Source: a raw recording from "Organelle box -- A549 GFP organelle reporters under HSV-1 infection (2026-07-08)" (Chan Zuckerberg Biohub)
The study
Live human A549 lung adenocarcinoma cells, each well carrying one GFP-tagged organelle marker, are left uninfected or given mCherry-tagged herpes simplex virus 1 (HSV-1) at MOI 3 and imaged by spinning-disk confocal every 3 h. The archive pairs organelle reporters with label-free phase, viral and nuclear signals. For this marker there are 32 infected fields (wells B4, C4) and 18 uninfected fields (A4, D4).

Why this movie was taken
It is one infected field of many, not chosen for what it shows, and may be uneventful. Top left: GFP-PEX3, a peroxisome marker (maximum projection, perhaps not the cells' whole depth). Top right: label-free phase, one plane. Bottom left: viral mCherry, which fills infected cells, one plane. Bottom right: Hoechst (DNA), one plane. Seven frames at 0, 3, 6, 9, 12, 15 and 18 h after virus addition; 0.351 µm per pixel. Fluorescence is reduced in size, at gamma 0.7 and fixed contrast; bright parts can saturate. There is no correction for bleaching, drift or focus. Cells can move, divide or detach unseen between frames.

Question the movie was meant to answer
Do peroxisome signal, cell shape, nuclei and viral mCherry change over 18 h after virus addition, and if so when and in which cells, compared with uninfected fields?

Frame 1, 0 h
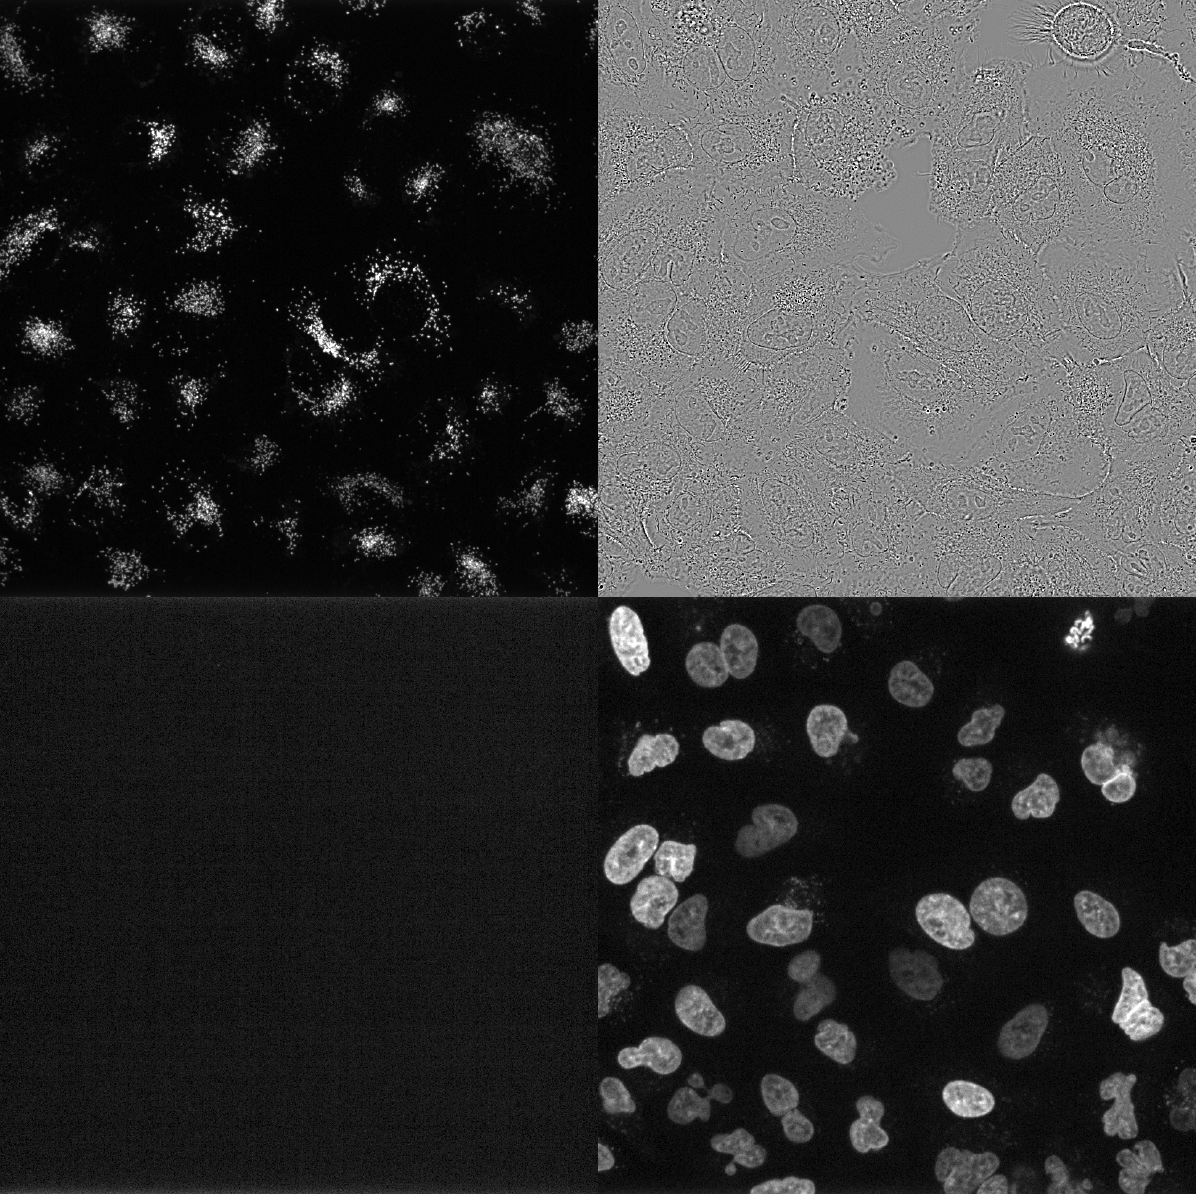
These A549 cells are an epithelial-type lung carcinoma line, and GFP-PEX3 marks their peroxisomes. PEX3 sits in the peroxisomal membrane and receives newly made membrane proteins; the organelles oxidise very-long-chain fatty acids, help make plasmalogens, handle peroxide and host some antiviral MAVS signalling. HSV-1 delivers its genome through nuclear pores, then expresses genes in a cascade, replicates DNA and assembles capsids in the nucleus. In other cells, herpesviruses increase peroxisome numbers and plasmalogen synthesis, apparently to support envelopment, so the experiment asks whether and when peroxisomes change here.

At virus addition the cells look uninfected: mCherry shows only background, as expected before viral genes have been expressed. The cells form a flat, nearly confluent sheet with a few gaps. Their peroxisomes are separate puncta, mostly gathered beside the nucleus and sometimes curving around it, with abundance or reporter level differing between cells. Most nuclei have textured chromatin, but several are lobed or accompanied by small DNA bodies, probably reflecting this line's chromosomal instability; such shapes cannot later be blamed on virus alone. One rounded cell, held by retraction fibres, contains bright, condensed DNA clumps and is probably in mitosis, although early death is possible.

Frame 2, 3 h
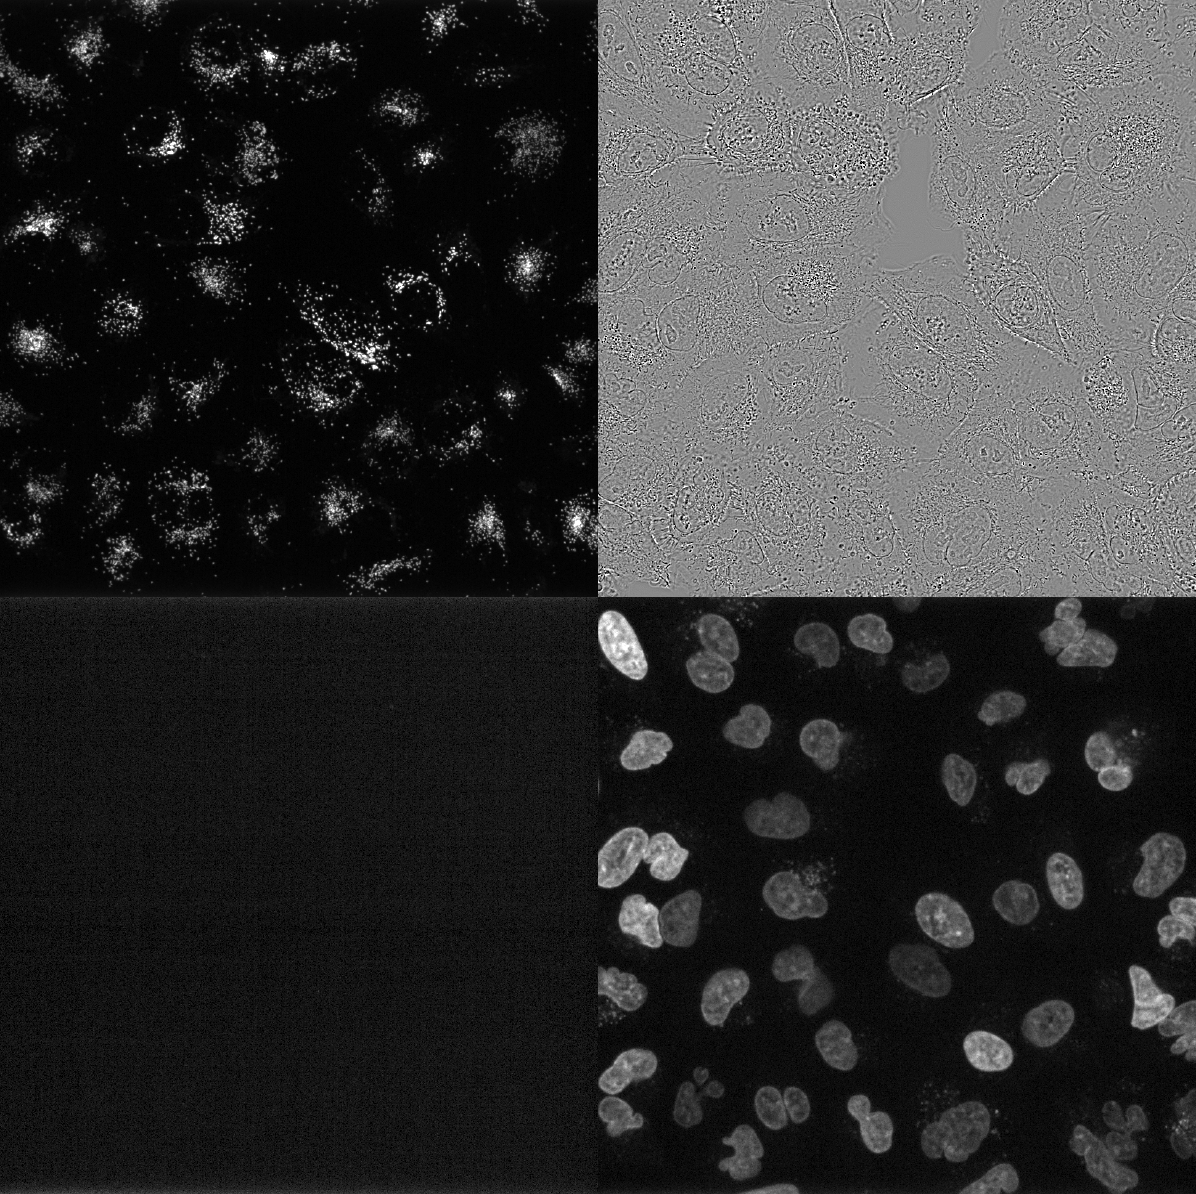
Any virus inside these cells is still hidden at 3 h. mCherry stays at background everywhere, so no cell can yet be called infected. In other HSV-1 infections, immediate-early and early genes are usually active by now, so reporter accumulation and mCherry maturation may simply lag entry.

The visible changes look like ordinary epithelial behaviour. Cells have spread into much of the lower gap. The rounded cell has gone, and flattened cells with clustered, lobed nuclei occupy its area. It probably completed or slipped out of mitosis, which weakens the early-death alternative, though detachment and replacement by neighbours remain possible.

Peroxisomes remain separate puncta with no field-wide rise in PEX3 signal. They have redistributed within some cells, probably by microtubule transport and changes in cell shape. Near the centre, one cell has narrowed, its nucleus looks smaller and its peroxisome ring is tighter; without mCherry, this could be motility rather than viral damage. The other nuclei keep textured chromatin without a consistent virus-like change.

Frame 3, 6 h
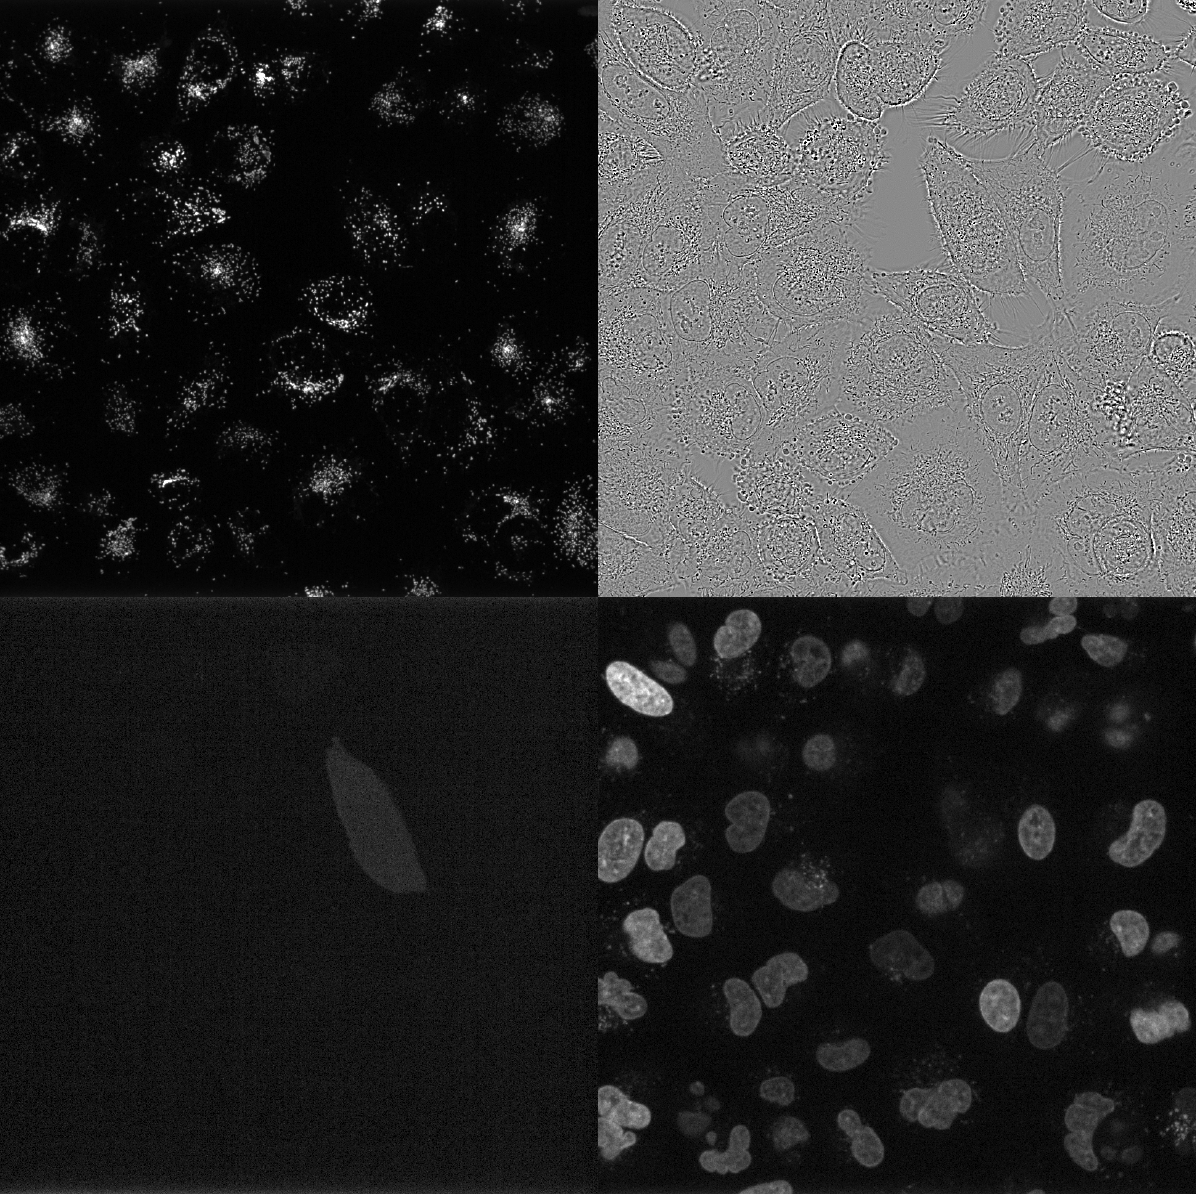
The first cells are now visibly expressing viral genes: one spindle-shaped cell beside the central gap fills faintly but evenly with mCherry, nucleus included, and a thick, rounded cell near the upper gap is only just above background. The delay since 3 h fits the time needed for viral expression and mCherry maturation. At MOI 3 most cells should receive virus, and even at MOI 5 reporter onset in another cell system varied by more than 3 h (PMC5671993), so their neighbours are probably lagging rather than uninfected, though this frame cannot tell.

The spindle cell's Hoechst signal is dim and poorly defined. Replicating viral DNA can displace host chromatin, but its nucleus may simply lie outside the single plane. Its peroxisomes remain separate puncta spread along the cell, without an obvious PEX3 increase.

Several cells in the upper sheet have pulled in, thickened and left retraction fibres, and some of their nuclei blur, probably because they have risen out of focus. One cell toward the right edge looks blebbed. In other HSV-1 infections, cytoskeletal and adhesion changes cause such rounding. Uninfected fields keep closing their gaps over the same hours, apart from mitotic rounding, so an early virus effect is more likely than culture stress even where mCherry is not yet clear.

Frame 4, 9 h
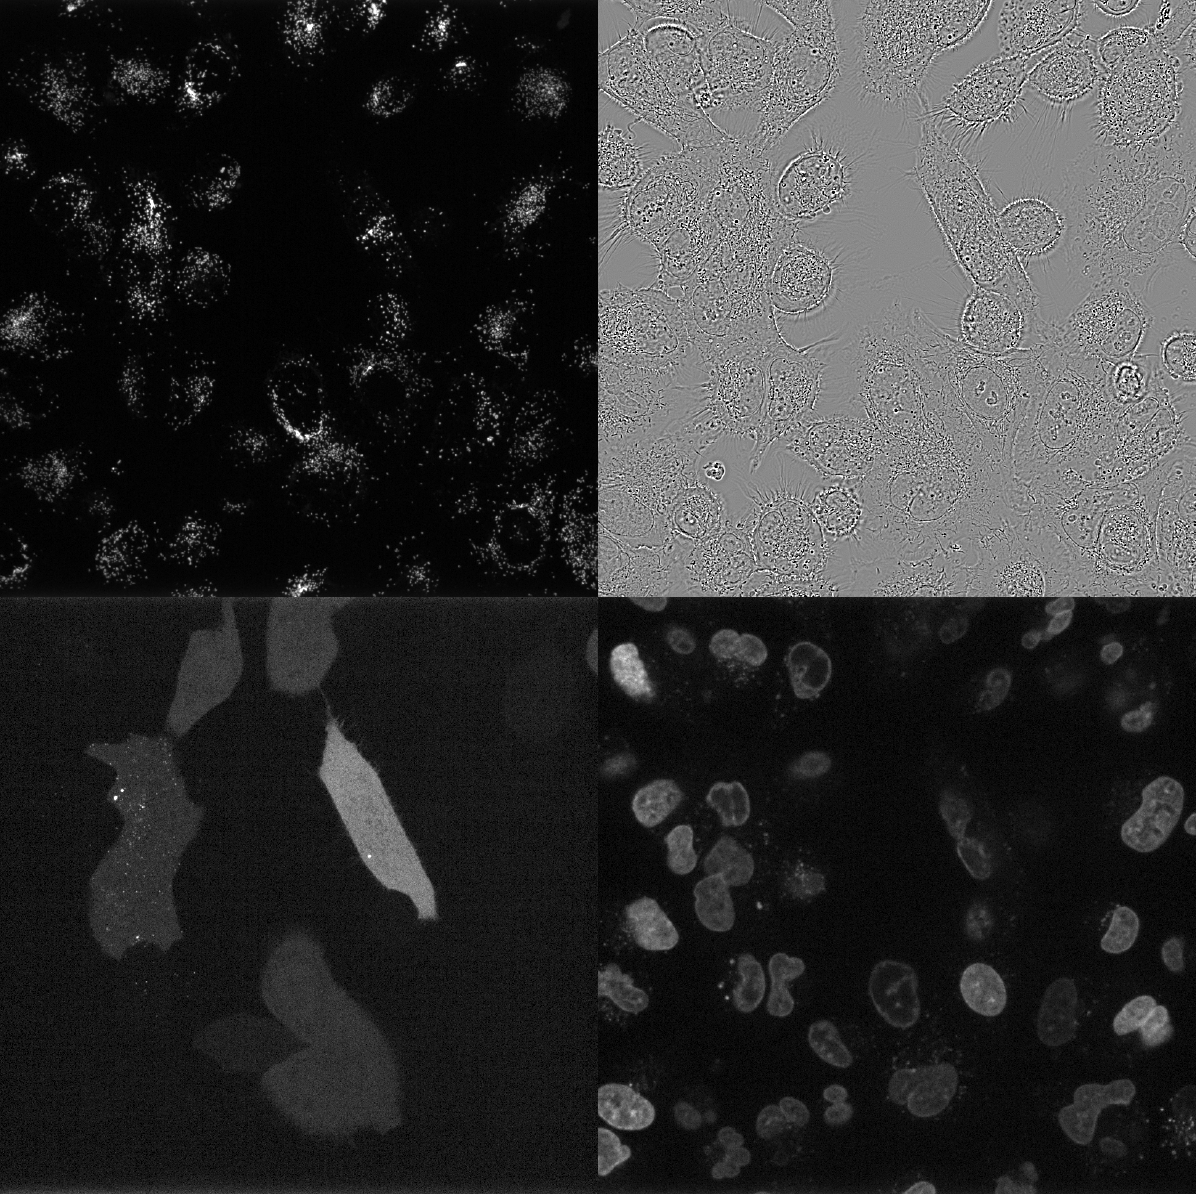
HSV-1 gene expression has now spread across a visible but unsynchronised set of cells. The first infected cell's mCherry has risen about sevenfold since 6 h, while cells at the upper edge, to the left and in the lower centre have newly become faintly positive. These cells probably received virus at the start and lagged, although secondary spread is possible.

Several positive cells now have hollow-looking nuclei with DNA pushed to the rim, as expected when viral replication compartments displace host chromatin (PMC6832731). The first cell now shows two thin-rimmed nuclei, which favours that reading over focus alone at 6 h.

Fusion probably begins in this interval. To the left, one continuous, evenly filled mCherry area holds about three nuclei, with peroxisomes crowded between them. In the lower centre, two cells that lay apart at 6 h now share nearly equal mCherry across one outline: an oval nucleus ringed by a dense peroxisome arc and, about 33 µm away, a nucleus that was already lobed before infection showed. Abutting infected cells could look similar.

PEX3 signal across the field has slipped to about two-thirds of its starting level, while uninfected fields stay level. Retraction has bared about a tenth of the field, whereas uninfected sheets keep closing. Several newly rounded cells bordering the gap have no more than marginal mCherry, so virus-driven rounding before clear reporter is now the likeliest reading.

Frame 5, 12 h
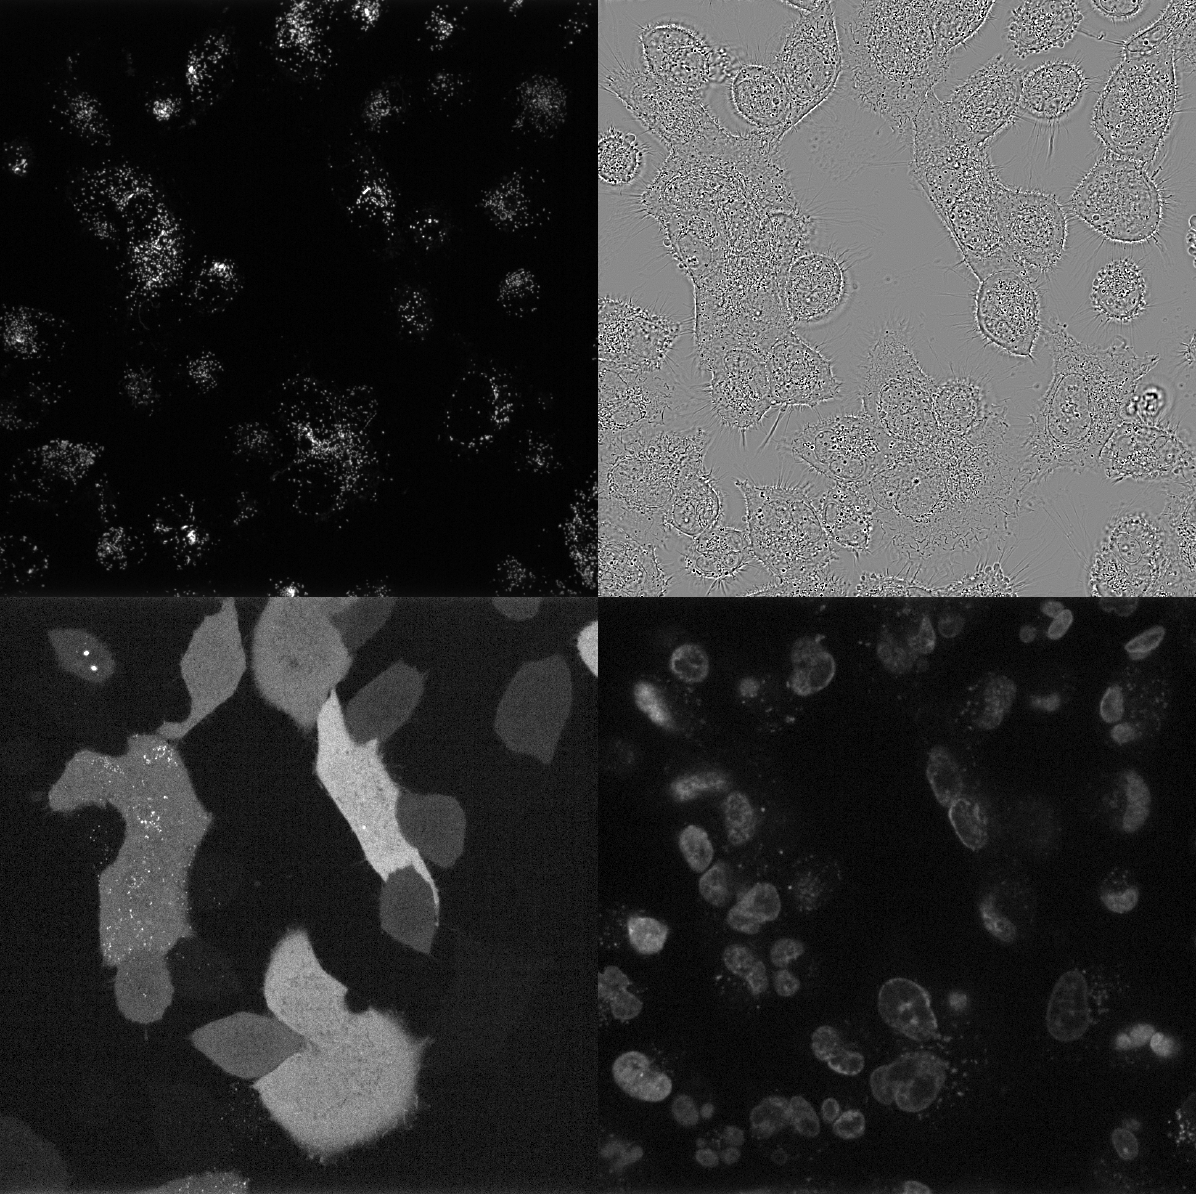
Infection is now advancing on two fronts: viral expression climbs steeply in early-positive cells and appears in new ones, so that about 40% of the cell-covered area is positive against 19% at 9 h. The fused lower-central cell rises from faint to bright mCherry, while rounded cells bordering the first infected cell turn clearly positive. They rounded while mCherry was at most marginal, which favours early infection over mitosis or stress for these cells. They may be late starters or recipients of cell-to-cell spread; other rounded cells across the gap remain near background.

The left mCherry area has extended over a neighbouring area at matching intensity and now holds four or five nuclei instead of three, strengthening the case for fusion, probably driven by viral glycoproteins. Its mCherry puncta have multiplied; they could be reporter aggregates or degradative compartments.

In the lower-central cell, the peroxisome arc has dispersed and puncta gather between nuclei with marginated DNA, probably through microtubule reorganisation or fusion. PEX3 signal across the field is now about half its starting level although nuclei are not fewer. Uninfected fields imaged the same way hold their level, so bleaching alone does not explain the difference; reduced PEX3 synthesis or peroxisome loss could, as could rounded cells carrying peroxisomes out of the imaged depth. There is no sign of proliferation. Retraction now bares about 17% of the field, with further gaps toward the right.

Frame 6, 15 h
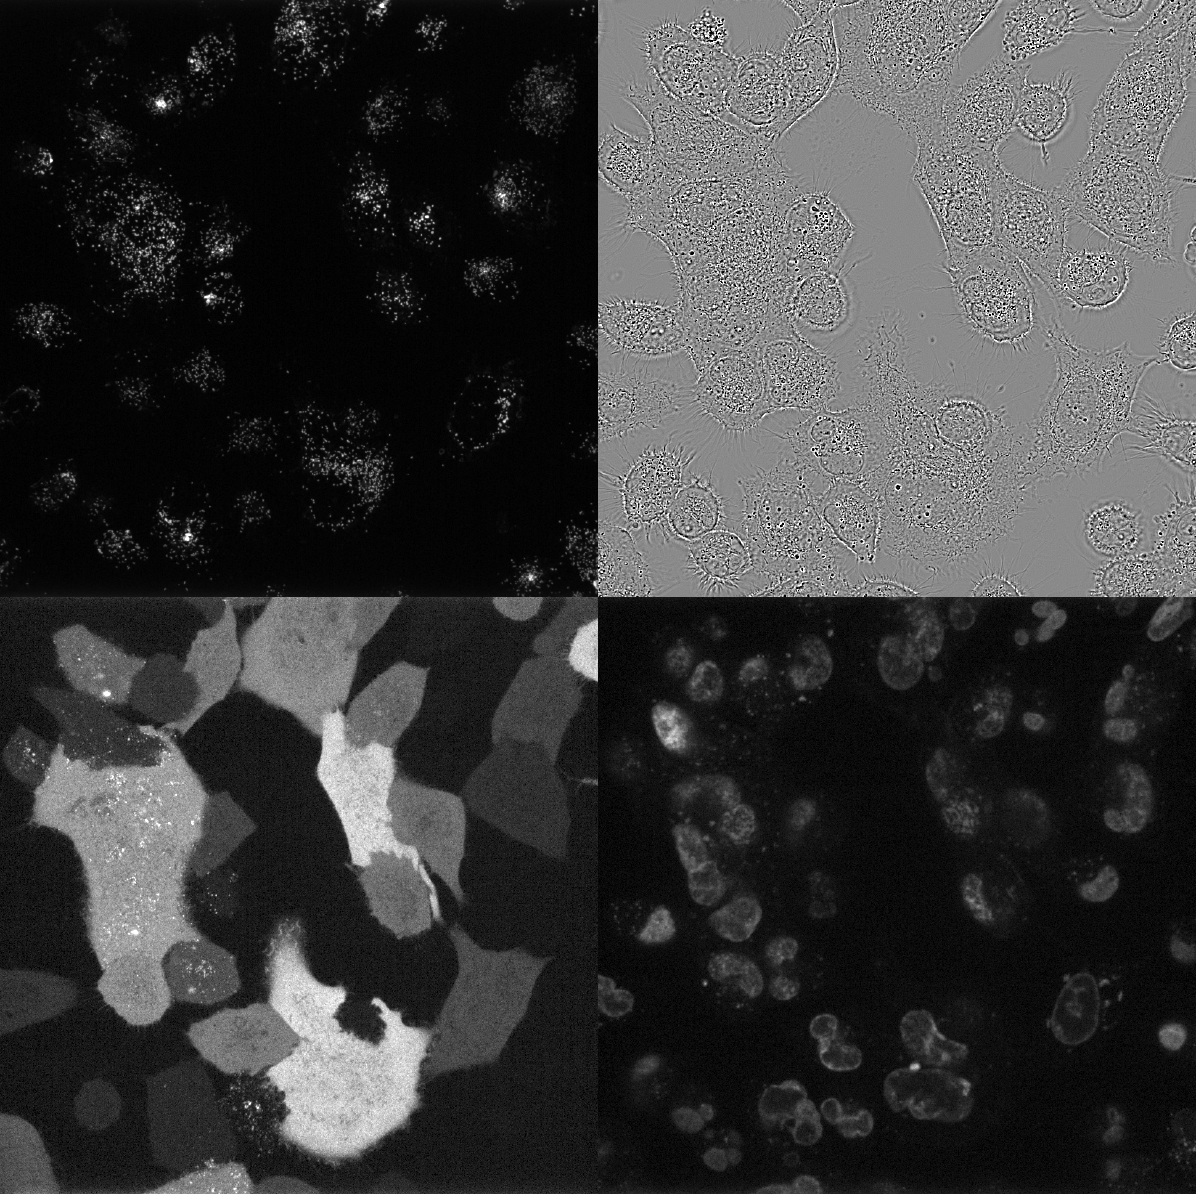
Infection has become the rule in this field: positive cells now cover about two-thirds of the cell area, up from about 40% at 12 h. Rounded cells along the left side of the gap and flat cells toward the right brighten. One flat cell beside the lower mass, barely above background with rim-weighted DNA at 12 h, is now plainly positive with a hollow nucleus, so its nuclear change came with the earliest reporter, well before bright mCherry. Late start after the initial dose and secondary spread both remain possible.

The left and lower-central masses keep accumulating mCherry, each even throughout despite holding more than one nucleus, which supports shared cytoplasm. About five nuclei now form a compact chain in the left mass; the oval and lobed nuclei of the lower mass have closed from about 28 to 21 µm. Fusion is selective, though: a dim cell indents the left mass and a rounded, near-background cell indents the lower one, both with sharp intensity steps, so their membranes probably remain intact. Some dim neighbours contain mainly mCherry puncta, possibly material taken up from infected cells.

Peroxisomes in the left mass have spread from an elongated band into a broad scatter, while the lower mass now holds them around its grouped, marginated nuclei. Field PEX3 stays at about half its starting level, favouring redistribution without proliferation.

